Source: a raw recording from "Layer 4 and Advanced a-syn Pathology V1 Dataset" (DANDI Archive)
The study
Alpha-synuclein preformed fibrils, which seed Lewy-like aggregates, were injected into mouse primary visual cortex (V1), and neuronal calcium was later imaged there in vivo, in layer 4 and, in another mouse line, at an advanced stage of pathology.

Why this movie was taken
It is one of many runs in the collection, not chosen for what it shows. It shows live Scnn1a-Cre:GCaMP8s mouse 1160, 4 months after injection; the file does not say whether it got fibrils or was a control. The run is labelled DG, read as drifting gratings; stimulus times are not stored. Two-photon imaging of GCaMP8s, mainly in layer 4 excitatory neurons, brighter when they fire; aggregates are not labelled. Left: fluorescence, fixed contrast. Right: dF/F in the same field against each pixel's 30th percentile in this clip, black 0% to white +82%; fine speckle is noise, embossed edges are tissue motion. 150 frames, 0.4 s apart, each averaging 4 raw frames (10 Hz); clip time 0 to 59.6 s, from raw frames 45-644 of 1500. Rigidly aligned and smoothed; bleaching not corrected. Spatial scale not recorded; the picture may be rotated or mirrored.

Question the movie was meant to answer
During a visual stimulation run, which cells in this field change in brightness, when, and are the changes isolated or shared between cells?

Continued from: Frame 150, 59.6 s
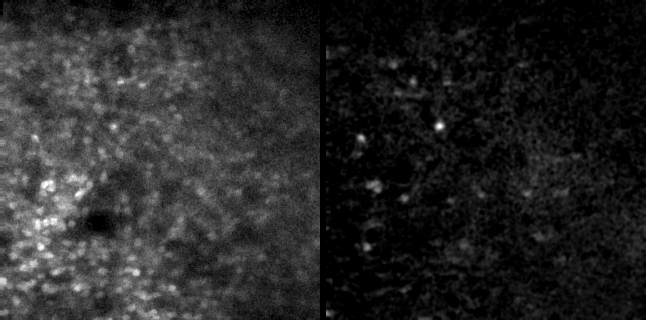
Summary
Layer 4 excitatory neurons pass thalamic visual input into the cortical circuit. Their spikes admit calcium, which brightens GCaMP8s until it is cleared. Over this minute they fired in small, changing groups. At 0 s, separate somata were active while most of the dense flank was near baseline. At 14.4–16.0 s, several distant cells overlapped, led by one beside the dark gap. Around 22–25 s, activity lay mainly beyond the flank. At 27.2 s a deep flank soma switched on and stayed elevated until about 32.4 s. A scattered group followed at 34.0 s and the busiest moment came at 36.4 s, with about 30 cells active against a typical 11. Another group appeared at 38 s, one soma dominated from 40.0 to 42.8 s, and cells near the gap took over by 44.8 s. Flank and lower-edge cells returned at 46.8–51 s, scattered cells at 53–54 s and flank cells at 56 s. After a lull near 58 s, recruitment began again. A diffuse haze rose and fell throughout on a 4 s beat.

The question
Partly answered. Individual somata throughout the field brighten, in the dense flank, beside the dark gap and beyond it. Their changes are mostly staggered, lasting from under a second to about ten seconds. Some are shared: separated cells overlap at 14.4–16.0, 22.0–23.2, 34.0 and 36.4 s, and a distant close pair brightens together around 7 s and again at 15.6 s. Others are largely individual, such as the deep flank soma at 27.2 s and the soma sustained from 40.0 s. At 23.2 and 44.8 s, distinct somata remain bright while the haze is low. The most widely shared change is the haze. Its 4 s beat makes visual drive likely for the diffuse signal, but the somata's pooled turnover showed no such beat, so visual and spontaneous firing of single cells stay unresolved without stimulus times. Motion obscures weaker cells.

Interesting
First, the haze fell at every 4 s step from 12.8 to 56.8 s, and folding at 4.0 s explains about a quarter of its variation. The same beat appears in four other grating runs, three from other mice, but not in a spontaneous run from this mouse a month later. The haze scales with resting fluorescence and raises silent somata proportionally less than the tissue between them (about 22% against 29%), which fits neuropil better than stray light or a change in overall gain; focus may still contribute. In other work, V1 neuropil responds to gratings more reliably than nearby cells (PMC5519560). I am confident of the beat, moderately so of neuropil. Stimulus logs, and a blank-screen run with the same light timing, would test it.

Second, some neurons are recruited again. A soma beside the gap is active near 15, 23, 34 and 54 s, a distant soma at 23 and 34 s, and one deep flank soma at 46.8 and again at 50.4 s. They might share tuning to repeated stimuli. I am fairly sure of the repeats but not their cause. Aligning the full run to stimulus times and measuring trial-to-trial correlations would test this.

Third, response durations differ: one deep flank soma stays elevated from about 8 to 18 s and another for five seconds from 27.2 s, whereas a flank cell at 48.4 s flashes for less than a second. Firing adaptation or drive may differ, or calcium handling; confidence is high for the difference, low for mechanism. Targeted electrophysiology with simultaneous imaging would distinguish these.

